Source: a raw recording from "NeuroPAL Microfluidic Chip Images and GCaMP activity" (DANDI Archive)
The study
Young adult C. elegans of a NeuroPAL strain, whose colour code lets neurons be identified in a separate still image, are imaged while two odours and a salt are presented. It asks how activity across the identified head neurons represents chemical stimuli.

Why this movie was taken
It is one of many such recordings, each from one worm, with stimulus order varying between worms; it was not chosen for what it shows and may be uneventful. Worm 20190924_02 (strain OH16230) is semi-immobilized in a microfluidic chip. All neurons express nuclear GCaMP6s: round spots are nuclei, brighter when calcium rises. Ten-second pulses: 2,3-pentanedione 19.8 to 29.8 s, 2-butanone 79.8 to 89.8 s, 160 mM NaCl 139.8 to 149.8 s. There is one grey panel, a spinning-disk maximum projection of 21 planes 1.5 µm apart, so nuclei at different depths can overlap. Three volumes (4 per second) are averaged per frame, about 0.75 s; 240 frames cover 0 to 179.2 s, an excerpt of a longer recording. Pixels are 0.267 µm; the image is enlarged 2x. Contrast is fixed, gamma 0.7; motion and bleaching are uncorrected. The picture may be rotated or mirrored. Neuron identities are not labelled; fine specks behind the brain are probably autofluorescent gut granules.

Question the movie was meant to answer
Do any head nuclei change brightness in relation to each chemical pulse, which ones, when, and how does this compare with changes outside the pulses?

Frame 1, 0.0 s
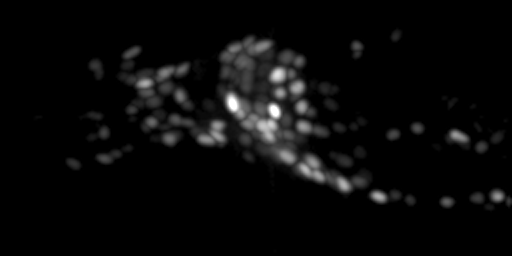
The filmed system is the head brain of a young adult worm, where chemosensory neurons pass signals through the nerve ring to interneurons and motor neurons that set movement. Every neuron carries GCaMP6s in its nucleus, so each spot reports nuclear calcium, a slightly slowed and smoothed echo of the cell's electrical activity. The nose probably lies toward the sparser anterior ganglion. Behind it, a darker gap probably marks the nerve ring, which is mostly neurites, and then come the crowded lateral and ventral ganglia. A file of nuclei trailing tailward is probably the retrovesicular ganglion and ventral nerve cord, which marks the ventral side.

The experiment will ask which cells encode two odours and salt. In other work, AWA depolarizes to diketones such as pentanedione, AWC is inhibited by butanone and rebounds when it is removed, and ASEL and ASER respond to salt increases and decreases respectively.

Now, about 20 s before the first pulse, the worm is unstimulated. Two nuclei in the main ganglia are at the display limit and several neighbours are moderately bright, while many are dim. One frame cannot separate high calcium from strong reporter expression or overlapping nuclei, so this is only a baseline. Spontaneous activity is likely, but only changes over time can show it.

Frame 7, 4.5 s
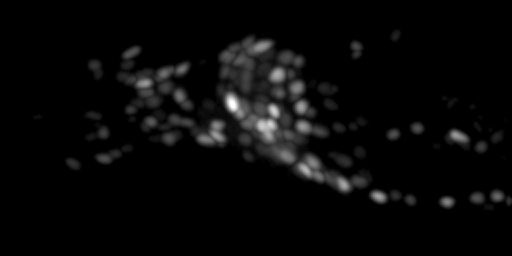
A set of head neurons lowers its calcium together, with no odour or salt present, so this is the spontaneous activity the first frame could not reveal. One of the two nuclei at the display limit, the more posterior one, holds until about 3 s and then drops steeply by 4.5 s. The large bright nucleus dorsal to it, the small nucleus between them, a posterior neighbour and some ventral ganglion nuclei fade over the same second or two. The other brightest nucleus stays at the limit, many nuclei hold steady, and a dorsal nucleus and one in the ventral cord brighten slightly. That selectivity argues against bleaching or a focus shift.

In other immobilized worms, reversal-promoting neurons such as AVA, AVE, RIM and AIB switch off together as forward-promoting cells rise. This is probably such a motor-command transition, though identities and direction are unconfirmed. Later responses must be judged against these internal switches.

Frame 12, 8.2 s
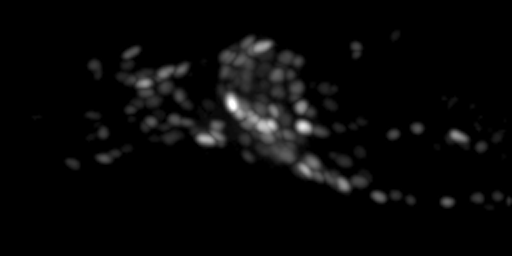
The spontaneous switch now shows its other half: as one group of neurons keeps losing calcium, a smaller group gains it, still more than 10 s before any odour. The large dorsal nucleus, its posterior neighbour, the small central nucleus and parts of the ventral ganglion decay smoothly, mostly by about 6.7 s. Several ventral cord nuclei, probably motor neurons, dim too. Meanwhile a nucleus at the posterior edge of the main ganglia brightens, fastest until 6 s, and approaches the display limit. A nucleus in the chain behind the brightest cell and one ventral to the nerve ring gap climb more gradually.

Opposite changes in neighbouring cells strengthen the case for a network state change over bleaching or focus drift. The smooth decays probably reflect calcium clearance and slow GCaMP6s release after drive stops. The risers could be forward-promoting cells such as AVB or RIB, but without identities or movement the direction remains a guess.

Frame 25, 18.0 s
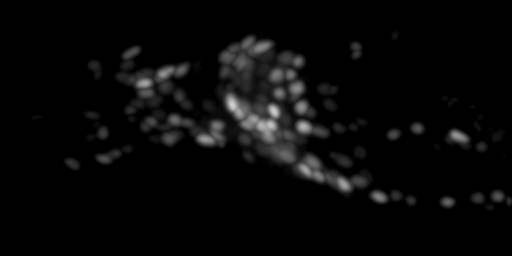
The network flips back: the neurons that switched off together around 4 s regain calcium together, nearly 2 s before the first odour pulse is due. They stay low until about 16 s, then by 18.0 s the central nucleus that dropped first, the large dorsal nucleus, the small one between them and the posterior neighbour have all brightened steeply. A nucleus ventral to the nerve ring gap and some ventral cord nuclei join them. The earlier riser at the posterior edge of the ganglia dims at the same step, as expected if the two groups hold opposing states. Strong coupling within the group, perhaps through gap junctions, could explain the shared onset.

Other cells lead the flip. Two small dorsal-posterior nuclei and two anterior-ganglion cells climb from about 11 to 16 s, and a dorsal-edge nucleus makes a spontaneous pulse that peaks near 16 s and falls as the flip begins. The brightest nucleus stays at the display limit until about 13 s and only then declines.

If the group is the reversal circuit, this would be a fictive reversal starting. Given the listed timing it is spontaneous, and it will overlap any pentanedione response.

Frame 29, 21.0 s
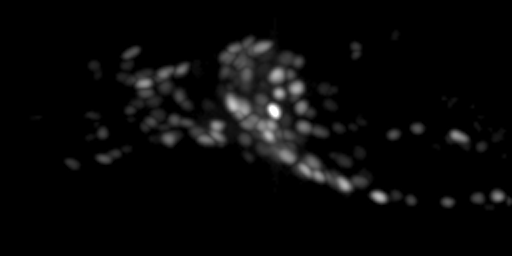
The reversal-like group keeps building calcium through the listed odour onset at 19.8 s. Its central nucleus reaches the display limit by about 20 s, hiding any further rise, while the large dorsal nucleus, its small neighbour and the posterior one climb more gradually. The opposing riser at the posterior edge of the ganglia keeps falling, as do the small nucleus behind the large dorsal one and two ventral ganglion nuclei. In the ventral cord some nuclei brighten and at least one dims, consistent with motor neurons serving opposing programmes. Because these trends began before the pulse, they are best explained by the spontaneous flip.

A separate set of cells is flat through 20.2 s and steps up together at 21.0 s, about 1 s into pentanedione. An anterior dorsal nucleus doubles its signal, a fainter central nucleus nearly does, the cell just behind the formerly brightest nucleus rises by about half, and an anterior-ganglion cell next to the nerve ring gap begins to brighten. Such a shared, abrupt start is what odour delivery should produce, in AWA-like sensory cells or their partners, but identity is unknown and the rises must persist.

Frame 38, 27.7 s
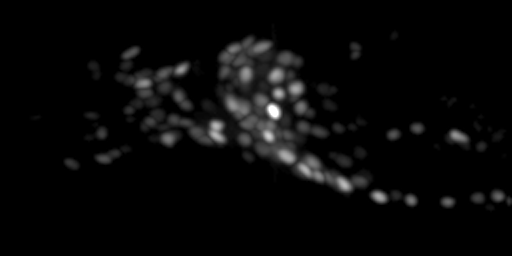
Pentanedione-linked cells now show two time courses. The anterior dorsal nucleus in the main ganglia keeps gaining calcium from 21.0 to about 24 s, then holds near a plateau at almost four times its pre-odour signal while the odour is still listed as on, and the fainter central nucleus follows. The cell just behind the formerly brightest nucleus and the anterior-ganglion cell next to the nerve ring gap instead peak at 22 to 23 s and then decline with odour present, as adapting responses would. The anterior-ganglion cell lies far from the fading brightest nucleus, so overlap does not explain its decline. Sustained and adapting sensory cells, or one type driving the other, would fit, though this is one trial.

The reversal-like state itself continues. Its central nucleus remains at the display limit and its dorsal and posterior partners hold roughly steady, while the opposing riser at the posterior edge fades further. A ventral cord nucleus brightens, probably a motor neuron joining this state.

Two nuclei ventral to the nerve ring gap rise gradually as a neighbour dims, and the most dorsal-posterior anterior-ganglion nucleus climbs steadily throughout. These slow changes look more like ongoing circuit activity than odour detection.

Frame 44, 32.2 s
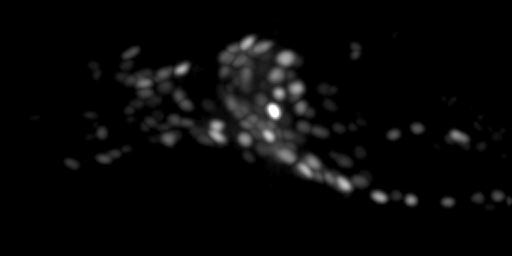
The sustained odour candidate loses its calcium as pentanedione is withdrawn, which strengthens its case as an ON response. The anterior dorsal nucleus slips slightly before the listed offset, then falls clearly from 30.0 s and has lost about half its signal by 32.2 s. The fainter central nucleus follows, and the two adapting cells drop to or below their pre-odour level. A rise and fall bracketing the pulse is expected of an AWA-like sensory neuron or its downstream partner, with the tail set partly by slow calcium clearance and GCaMP6s release.

A large dorsal-posterior nucleus gains calcium steeply after offset, mainly from 30.7 s. This is a possible OFF response. AWC-OFF senses pentanedione (PMC2213652), and AWC cells are activated by odour removal in other work, but one trial cannot exclude spontaneous activity. A dorsal-edge nucleus also brightens strongly, yet it starts near 28.5 s, before offset, and the same cell pulsed at 16 s without any odour, so it is better read as spontaneous. A cell just behind the nerve ring gap starts near 29 s and is likewise not tied to offset.

The reversal-like group is no longer uniform: its large dorsal member fades while the central nucleus stays saturated, so the state has not clearly ended.

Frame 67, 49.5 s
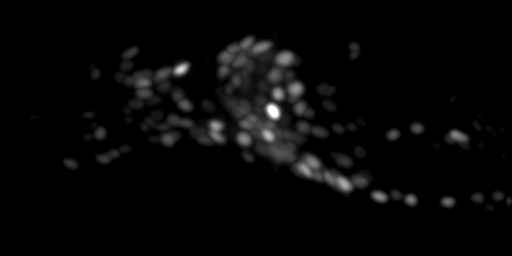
The brain relaxes after the pentanedione pulse, while the reversal-like state seems to persist. The dorsal-edge pulse peaks near 34.5 s, dims by 38.2 s and is close to its neighbours by 43.5 s. As it ends, a retrovesicular nucleus makes its own pulse, peaking near 44 s and fading by 50 s. The two cells were also out of step around 16 to 25 s, so they may alternate, as anti-correlated head motor neurons do in other restrained worms (PMC13661047).

The dorsal-posterior OFF candidate stays fairly bright until at least 46 s, longer than a brief OFF response. A faint nucleus just ventral to the anterior dorsal odour cell rises after offset and peaks near 35 s, another possible OFF response. The cell behind the nerve ring gap only eases, and one ventral ganglion nucleus fades into its neighbours by about 40 s.

The central nucleus never leaves the display limit, so its own decline could be hidden. An anterior-ganglion nucleus keeps its slow climb until about 42 s, then holds.

Farther back, two ventral cord nuclei pulse repeatedly, one about every 5 s at 35, 40.5 and 46 s, without moving. These are probably motor neurons; intrinsic rhythms are known in A-class ones (PMC5780044).

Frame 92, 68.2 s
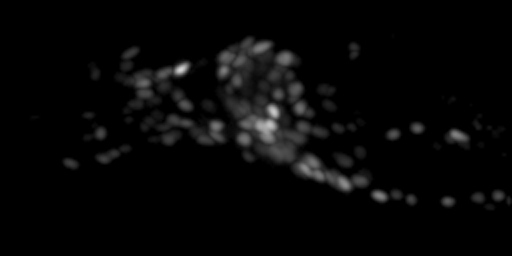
The reversal-like state ends spontaneously, about 12 s before butanone is due. Its central nucleus stays at or near the display limit through 66 s, then loses much of its calcium by 68.2 s. The small nucleus just dorsal to it and the larger posterior neighbour, already easing, decline with it. The state thus lasted nearly 50 s, far beyond the odour pulse.

The circuit shifts before this collapse. By 62.2 s one ventral cord nucleus has dimmed while two others and the pulsing retrovesicular one have brightened, suggesting that motor neurons change programme early. A pair of nuclei just ventral to the central cell climbs steadily from about 58 to 60 s, both members together and the posterior one slightly ahead. In other work, RIV and SMDV fire as reversals end in a turn; these cells may be comparable, but are unidentified.

The dorsal-edge nucleus pulses again, rising from about 50 s, peaking near 54 s and gone by 63 s, with no stimulus. Its recurrence makes an intrinsic or motor rhythm the likelier reading, and the retrovesicular cell again takes over as it falls.

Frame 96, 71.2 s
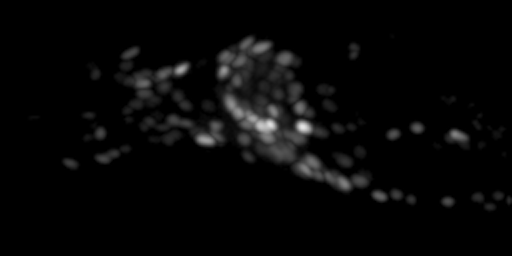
The brain completes its spontaneous switch: as the reversal-like group shuts down, the opposing set of neurons turns on, still more than 8 s before butanone. The central nucleus keeps losing calcium steadily, along with its small dorsal and larger posterior neighbours. What appears to be the same posterior-edge riser seen near 8 s begins brightening by 69.0 s, climbs steeply and reaches or nearly reaches the display limit by 71.2 s. This repeated opposition strengthens the two-state interpretation.

The switch recruits more cells than that one riser. A curved row of nuclei along the anterior-ventral margin of the main ganglia lights up from about 69.7 s, together with one ventral to the nerve ring gap. The bright pair beside the central nucleus stays active. These could be forward-promoting interneurons or head motor neurons, as with RIB and RME in other work, though turn-related cells remain possible. Two ventral cord nuclei dim, probably motor neurons of the ending state.

Butanone may therefore meet the opposite network state from pentanedione, complicating comparison.

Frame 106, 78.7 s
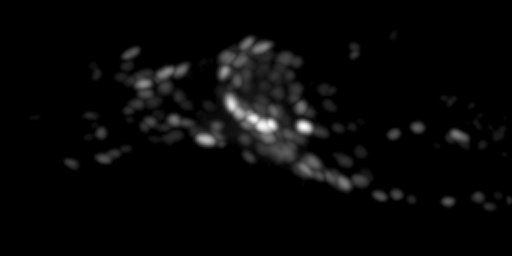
The opposing network state, forward-like if the earlier reading is right, consolidates in the last seconds before butanone. Its posterior-edge cell stays at the display limit, and the bright pair in the main ganglia stays high. The curved row is recruited in a staggered way: the cell just anterior to the pair climbs fastest until about 73.5 s, whereas the anterior-most member rises more slowly, approaching the limit by 78.7 s. These cells probably receive shared drive and integrate it at different rates, or the slow nuclear calcium signal lags differently in each.

The former reversal-like central nucleus keeps losing calcium, with its posterior neighbour and a dorsal-posterior cell. A ventral cord nucleus also dims, probably a motor neuron of the ended state.

In the anterior ganglion, the cell nearest the nerve ring gap declines while two neighbours rise, a selective exchange that focus drift or bleaching alone would not readily explain. Because butanone is not due until 79.8 s, these ramps are a pre-stimulus baseline; continued brightening of the row would not by itself indicate odour sensing.

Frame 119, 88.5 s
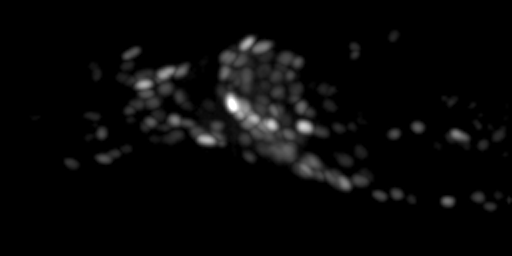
Butanone arrives during the forward-like state, and several cells change calcium within about 2 s of its listed onset. A nucleus just dorsal to the curved row starts by 81.0 s, peaks at 81.7 s at nearly three times its earlier signal and is back near baseline by 86 s with odour still on, as an adapting ON response might be. The cell just behind the row's anterior-most member rises by about half and stays up, and the anterior-ganglion cell next to the nerve ring gap more than doubles. Both also stepped up within about 2 s of pentanedione, so they are the best candidates for cells activated by both odours. The anterior dorsal pentanedione cell brightens too, but far less than before.

The bright pair splits: its anterior member loses about a third of its signal by 81.7 s and more than half by 86 s, while its partner declines slowly. Odour inhibition, as reported for AWC, is possible. A nucleus at the anterior margin also loses calcium, but it was already slipping by 80.2 s.

The row's anterior-most cell continues its pre-pulse climb to saturation, and the posterior-edge cell eases slightly, so the motor state is changing too. The dorsal-edge nucleus, already rising before odour, peaks near 87 s as another of its recurrent pulses.

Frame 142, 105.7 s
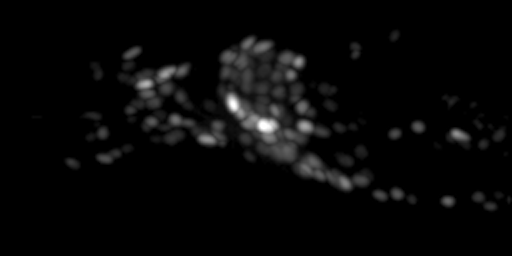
Butanone removal at 89.8 s is followed by an exchange of active cells, the clearest odour-linked pattern so far. The nucleus just behind the row's anterior-most cell, active since early in the pulse, loses most of its added calcium by 91.5 s, and the anterior-ganglion cell next to the nerve ring gap falls back to baseline in the same step. The anterior dorsal cell fades only slightly. The two sharp losses fit ON responses ending with the odour.

The anterior member of the bright pair, which dropped at onset, starts recovering at 90.8 s and is at the display limit by 94 s, where it stays. The large dorsal-posterior nucleus rises over the same seconds, doubling by 93 s, then fades by 105.7 s. It also rose after pentanedione was removed, which strengthens its case as an OFF cell. Inhibition and rebound in the pair member would suit AWC or an interneuron it drives, though this cell also switched on spontaneously near 60 to 75 s, so network state could contribute.

The row's anterior-most cell stays near saturation and the posterior-edge cell only eases, suggesting the forward-like state persists. Two smaller dorsal-posterior nuclei climb slowly from about 85 s and faster after 100 s, peaking near 105 s, probably spontaneously.

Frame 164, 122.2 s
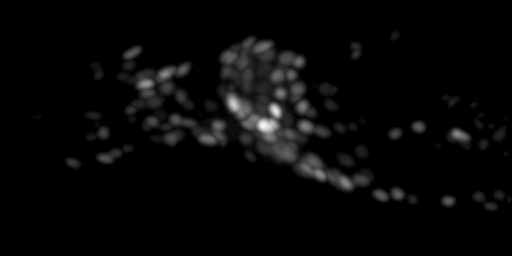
The network first tries and then completes a flip into the reversal-like state, both more than 15 s after butanone ended and well before salt. Between 105 and 109.5 s the posterior-edge cell, the row cell anterior to the pair, the nucleus ventral to the nerve ring gap and two anterior-ganglion cells dim together by about 40%. Over the same seconds the central nucleus and its partners brighten only slightly, and the retrovesicular cell makes a small pulse. By about 115 s most of the forward-like set has recovered, so this is an incomplete switch.

The full one follows: from about 120 s the posterior-edge cell dims, and by 122.2 s the central nucleus brightens steeply, with the small and large nuclei dorsal to it and their posterior neighbour. The same set switched together near 18 s, which supports strong coupling within it.

Two small dorsal-posterior nuclei peak at 105 s, just before the failed switch, fade, then peak again at 119 to 121 s, just before the complete one. Similarly placed cells also climbed before the 18 s flip, so they may bias the network toward switching without fixing the outcome.

The bright pair stays high, so it does not simply follow the two-state cycle. Salt may now arrive during the reversal-like state.

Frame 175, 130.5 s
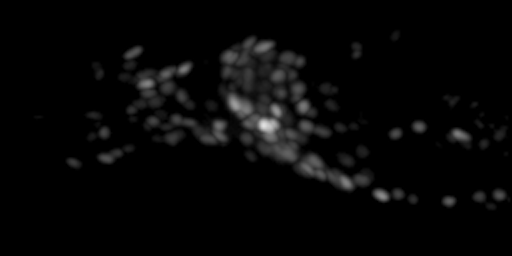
The reversal-like state proves brief this time and collapses spontaneously about 10 s before salt. Its central nucleus reaches the display limit by 123.7 s, holds until about 126 s, then loses most of its excess calcium between 127.5 and 130.5 s. The small and large nuclei dorsal to it and their posterior neighbour peak and fade with it, which again supports shared drive or coupling. This episode lasts under 10 s, against nearly 50 s earlier, so state duration varies widely without any stimulus, and salt is now less likely to arrive during this state, as I had suggested.

The motor output follows: one ventral cord nucleus and a more posterior one brighten by 123.7 s as a neighbour dims, probably motor neurons serving opposing programmes. Both outlast the central cell's peak and ease only partly. The two small dorsal-posterior nuclei that rose before the flip fade by about 125 s.

The opposing state has not clearly returned. The posterior-edge cell stays low, and the row's anterior-most cell dims until about 129 s, then recovers only slightly. An anterior-ganglion nucleus brightens from about 127.5 s, also spontaneously.

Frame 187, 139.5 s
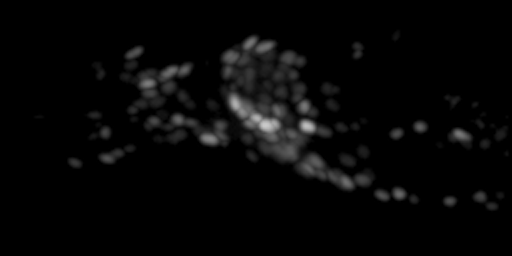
The network settles back into the forward-like state, completing the switch that seemed unfinished at 130.5 s, all before salt is due at 139.8 s. The reversal-like central nucleus and its large dorsal partner keep losing calcium, mostly by about 135 s. The posterior-edge cell brightens from about 131 s and levels off by 136 s, at roughly two thirds of the signal it reached before butanone.

The same wider set joins as near 70 s: the nucleus ventral to the nerve ring gap rises by 133.5 s, the cell just anterior to the bright pair climbs through 139 s, and the row's anterior-most cell gains more modestly. In the ventral cord, one nucleus dims as its posterior neighbour brightens, probably motor neurons trading programmes. The anterior-ganglion cell nearest the gap declines while a neighbour rises, a swap also seen before butanone, so it may follow network state.

The dorsal-edge nucleus begins another slow rise at about 131 s, doubling by 138 s, too early to be a salt response. Salt should therefore meet a forward-like state, as butanone did.

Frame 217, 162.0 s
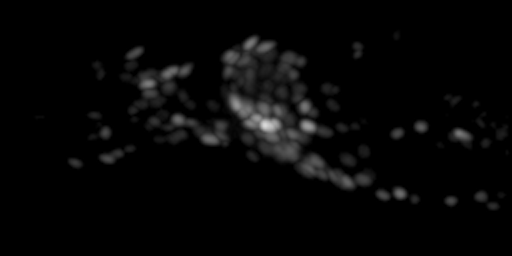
Salt drives the sharpest stimulus-locked exchange so far. From 141.0 s, about 1 s after onset, the bright pair's anterior member loses nearly half its signal within about 2.5 s. Over the same seconds a round nucleus just dorsal to the pair nearly triples and an elongated anterior dorsal nucleus more than triples, and the large dorsal-posterior cell doubles by 145 s. The round cell is not the central reversal-like nucleus beside it, and the elongated one lies just ventral to the pentanedione cell, which barely changes. The salt-activated cells thus differ from the odour-activated ones. The first two hold until about 149 s, fall by 150.7 s and are near baseline by 154.5 s.

The pair member is still low at 150.0 s but above its pre-salt level by 153 s. That repeats its butanone course, supporting suppression and rebound over network state. ASER is activated by salt decreases and ASEL by increases (PMC6333676), whereas AWC senses butanone and can respond to salt; identity stays open. The round cell is a possible ASEL.

The posterior-edge cell stays bright, so the forward-like state probably persists. A nucleus dorsal to the row and one near the nose brighten within about 2 s of offset, as possible OFF responses. The dorsal-edge cell peaks near 145 s, falls before offset and pulses again near 158 s, consistent with its own rhythm.

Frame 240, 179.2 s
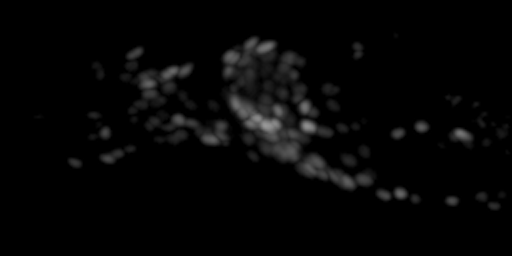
The brain settles after salt while the forward-like state wavers but does not flip. The bright pair's anterior member loses calcium gradually, by about 40% from 162 to 179 s, as expected of a decaying rebound, though it stayed high much longer after butanone, so network drive probably shapes it too. A nucleus just dorsal to the pair, possibly one of the OFF candidates, fades by about 171 s.

The posterior-edge cell and the cell just anterior to the pair dip together to a low near 171 s, then recover by 176 to 179 s, which argues against bleaching and suggests shared drive. The retrovesicular nucleus pulses near 168 s, and one small dorsal-posterior nucleus rises slightly just before the dip. The reversal-like group is barely recruited. The sequence repeats the incomplete switch near 109 s, so failed transitions seem part of this network's repertoire.

Overall, the pair member's suppression and recovery with butanone and salt, and the paired cells activated by both odours, are the best stimulus-linked candidates. Single trials against large spontaneous switches keep all of them provisional.

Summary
The head brain combines chemosensory input with a self-sustaining network that sets motor state, read here through nuclear GCaMP6s, a slowed echo of neuronal activity. Two groups of neurons held opposing states throughout. The reversal-like group shut down near 4 s, returned at about 18 s, stayed on until about 67 s, and reappeared only from about 121 to 129 s. The posterior-edge cell and its partners were active between these episodes, but dipped together near 109 and 171 s without a full switch. The labels reversal-like and forward-like are guesses, since identities and movement were not measured. Faster rhythms ran alongside: a dorsal-edge and a retrovesicular nucleus pulsed repeatedly and tended to alternate, and two ventral cord nuclei, probably motor neurons, pulsed about every 5 s.

Sensory-like changes rode on this activity. Separate cells rose with the odours and with salt, and one member of a bright pair was suppressed during butanone and salt, then recovered after each. Overall dimming by 179.2 s may include bleaching, but selective, opposing changes cannot be explained by bleaching alone.

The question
Partly answered. With pentanedione, an anterior dorsal nucleus rose nearly fourfold from 21.0 s, plateaued, and fell from 30.0 s; a fainter central nucleus followed it. Two cells, one just behind the row's anterior-most nucleus and one in the anterior ganglion next to the nerve ring gap, rose within about 2 s of both odours and fell back by their end, adapting more with pentanedione. The bright pair's anterior member dropped by 81.7 s and recovered from 91 to 94 s around butanone, then dropped by 143.2 s and recovered by 153 s around salt. A round nucleus dorsal to the pair and an elongated one, distinct from the pentanedione cell, rose with salt and faded by 154.5 s. A dorsal-posterior cell rose after each odour ended and during salt. The dorsal-edge cell's changes around all three pulses are not evidence of sensing, because it also pulsed near 16, 54, 104 and 118 s. Spontaneous changes were as large or larger: the flips near 4, 18, 68, 122 and 128 s all fell outside pulses. With one trial per stimulus and no identities, the responses remain provisional, although nuclei in the main ganglia of three other worms in the dataset also fell during butanone and rose afterward.

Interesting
First, reversal-like episodes lasted nearly 50 s and then under 10 s, and two switches out of the forward-like state failed. The network may be bistable, with exits set by noise or slow adaptation. The differences are clear, their cause unknown. Longer recordings with NeuroPAL identities, and silencing of AVA or of the posterior-edge cell, would test this.

Second, one or two small dorsal-posterior nuclei gained calcium seconds before the complete flips at 18 and 122 s and the incomplete ones near 109 and 171 s, though the last rise was small. They might bias the network toward leaving the forward-like state, or simply share its input; confidence is low. Flip-triggered averages across worms, followed by optogenetic activation, would test it.

Third, the bright pair's anterior member was suppressed by both an odour and salt, while the cells activated by the odours were not activated by salt, and the salt-activated pair did not rise at odour onset. That selectivity argues against a simple response to the flow switch. The suppressed cell could be an AWC-like sensory neuron or sit downstream of several. Any response to pentanedione is masked by the flip at 18 s. Confidence is moderate. Buffer-to-buffer switches, repeated pulses and synaptic-release mutants such as *unc-13* would separate these.

